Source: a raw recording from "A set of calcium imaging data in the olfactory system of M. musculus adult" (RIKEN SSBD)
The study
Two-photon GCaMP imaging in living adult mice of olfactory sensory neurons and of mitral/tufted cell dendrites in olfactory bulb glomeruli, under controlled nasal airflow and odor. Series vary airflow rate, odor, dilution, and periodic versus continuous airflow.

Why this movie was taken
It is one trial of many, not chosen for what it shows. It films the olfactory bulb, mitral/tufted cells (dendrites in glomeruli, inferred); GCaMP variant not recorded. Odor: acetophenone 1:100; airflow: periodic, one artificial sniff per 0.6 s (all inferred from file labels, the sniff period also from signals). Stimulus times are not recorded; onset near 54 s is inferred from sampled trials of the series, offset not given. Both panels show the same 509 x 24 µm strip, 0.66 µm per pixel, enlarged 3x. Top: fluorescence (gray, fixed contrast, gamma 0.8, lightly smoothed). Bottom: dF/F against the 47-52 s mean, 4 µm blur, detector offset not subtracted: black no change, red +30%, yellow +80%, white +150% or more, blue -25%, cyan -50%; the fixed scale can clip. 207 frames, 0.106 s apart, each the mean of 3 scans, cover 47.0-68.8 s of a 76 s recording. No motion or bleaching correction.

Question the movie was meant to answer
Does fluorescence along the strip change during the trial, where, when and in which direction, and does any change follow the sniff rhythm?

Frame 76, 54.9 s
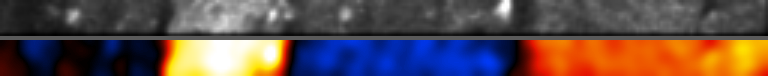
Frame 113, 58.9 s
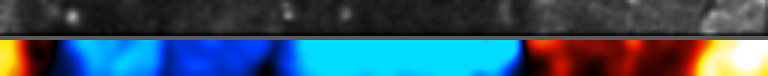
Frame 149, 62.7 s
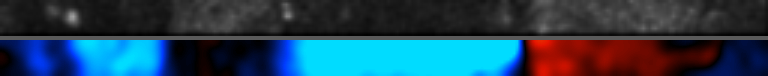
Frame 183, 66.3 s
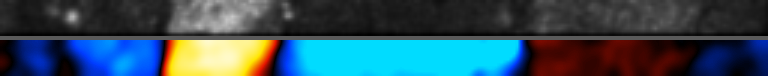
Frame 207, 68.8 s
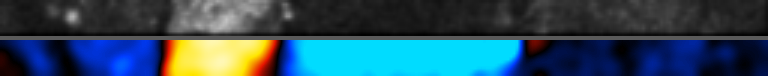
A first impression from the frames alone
One glomerulus goes from unmodulated odor excitation to silence, then to growing sniff-locked bursts after the probable odor offset. Seen: dendrites barely follow airflow before odor. They pass +150% at about 54.3 s with almost no sniff modulation, decline through their mean near 57 s, and sit below it until about 62-63 s. They then burst on every 0.6 s cycle, growing from about 15% to about 140%, while every other odor-driven region stopped near 60.3 s. Known: mitral/tufted glomeruli with high-affinity receptors can be non-monotonic in concentration. Inference: receptor neurons in depolarization block, or an inhibitory override, may be released as odor falls through an effective range. Rebound after inhibition or a genuine odor afterimage are alternatives. Growth over at least 6 s without decline is slow for simple rebound.

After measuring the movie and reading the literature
Silenced smell relay restarts sniff by sniff
In one trial, one relay station of the mouse olfactory bulb fired strongly when a smell probably started, fell quiet within about four seconds, and about two seconds after the smell probably ended began to burst with every artificial sniff, the bursts growing until they levelled off.

What could not be tested comes first: there was no sister trial, blank, weaker dilution, terminal imaging, odor or airflow record. The result is one glomerulus of six measured regions, in one of one movie, and its cause is untested.

Seen: this region, about 70 um wide and probably one glomerulus, barely follows the artificial sniffs before the probable odor. It rises at 54.3 s, peaks near 3.5 times baseline, shows little sniff rhythm, and falls below baseline within about four seconds. From about 62 s each 0.6 s sniff evokes a burst; 12 of 12 successive peaks rise, and burst size levels off after 66 s. Stable landmarks and texture, agreement between subregions and absence of saturation argue against motion, focus or display artefacts. Averaging three scans can shift sub-frame timing but cannot create this sequence.

The first reader is corrected on three points. Growth saturates. Neighbours did not all stop: the right field resumed by 61 s and the left patch regrew bursts from 64 s, while the 150 um stretch stayed flat. And three regions changed sniff phase across the odor, so a stimulator timing change is possible.

As they grow, the bursts come later: 44 ms at half-rise over 11 bursts, while the right field moves 22 ms earlier. A rising odor should make bursts earlier; a falling one, acting on receptor neurons that regain spiking, should make them later or longer. But the shift is smaller than one frame, widening bursts reproduce it in simulation, and the left patch shows a similar delay.

The sequence is known. In mice the glomerulus most sensitive to an odor responds to strong concentrations with a brief peak, a drop below baseline and a delayed rebound; receptor terminals adapt the same way, and depolarization block in the nose is the authors' model (PMC11633753). I put that explanation at about 50%. It is not a full match: their sensitive glomerulus lags others and peaks lower at strong concentrations, whereas this one is among the first and peaks high; and the left odor-driven edge shows no clear odor tail to drive the bursts. Release from bulb inhibition is the main rival (PMC11908152; PMC13066794).

Left as possibly new is the sniff-by-sniff form of recovery. I did not find it in the passages read, but the source paper, whose Figure 8 or S8 the file label names, could not be read. Weaker dilutions, blanks and terminal imaging would decide: block predicts sniff-locked bursts during weak odor and the same silence in terminals.

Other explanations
1. Bulb inhibition and its release (25%). For: non-monotonic mitral/tufted glomeruli attributed to inhibition (PMC11908152); OFF responses attributed to release of inhibition (PMC13066794); neighbours are suppressed in the same period. Against: suppression outlasts the odor-driven edges by about 2 s and recovery takes seconds; the 150 um stretch never recovers. Slow inhibition remains possible.
2. Slow receptor or mitral adaptation with altered post-odor gain to airflow (13%). For: airflow-driven L60 also recovers gradually and with a similar delay. Against: G70 overshoots its pre-odor modulation about tenfold.
3. Second odor, contaminant, or an airflow or sniff-timing change (10%). For: stimulus times unknown; file prefix reads Gua-Acp; three regions change sniff phase across the odor. Against: R runs at near-stable phase and amplitude from 61.5 s, when the bursts start; a rising odor would usually make bursts earlier.
4. Motion, focus, bleaching or display artefact (2%). Against: stable landmarks and texture, sharp borders, opposite behavior in adjacent regions, no saturation or repeated frames.

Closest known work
PMC11633753 (opened): nearest. The glomerulus most sensitive to ethyl tiglate gives, at strong concentrations, a short peak, a drop below baseline, and a rebound (1.35 dF/F) after odor whose delay grows with concentration; same adaptation in receptor terminals; modelled as depolarization block. Same: sequence and sign. Differs: other odor, no imposed sniffs, primary glomerulus lags at strong concentrations; passages read do not describe per-sniff bursts, their growth or phase. That sniff-resolved form is what is left as possibly new.
PMC13066794 (opened): ON and OFF responses anticorrelated in mouse mitral/tufted glomeruli, acetophenone included; proposed release from inhibition. Differs: no sniff resolution in passages read.
PMC11908152 (opened): non-monotonic mitral/tufted glomeruli, more so when sensitive; attributed to inhibition. Differs: concentration steps, not recovery within a trial.
PMC3027679 (opened, a check, no match for the words searched; abstract): nasal flow shapes rat bulb odor responses.
Tadres 2022 (depolarization block in olfactory sensory neurons) and Patterson 2013 (odor afterimage): seen only in reference lists; not opened.

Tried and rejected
Artefacts tested: frame repeats, saturation, lateral drift, texture loss, uneven subregions; none explains the event. The supplied frames each average 3 scans, the gray panel is lightly smoothed and the color panel is a 4 um blurred ratio to 47-52 s. Averaging can dull fast peaks and move sub-frame timing; it cannot create seconds of silence followed by growing bursts in one region. The ratio display can exaggerate percentages, but the event is in the gray panel. The excerpt ends at 68.8 s, so the end of the plateau is unseen; strip imaging hides the rest of the bulb.
Linear or exponential growth: worse than saturating. Wrong sniff period as cause of the delay: R drifts the other way. Fixed-phase growing bursts: 0.02 cycle in simulation, not enough; widening bursts 0.14, not excluded (assumed kinetics). Burst width: too coarse to show widening. Leak of G70 into L60: the late L60 phase is 0.61-0.62 in all four subdivisions, unlike G70 (about 0.53), so leak is unlikely. Regression of the 20% rise: invalid, times wrapped. Sister trial: unavailable.

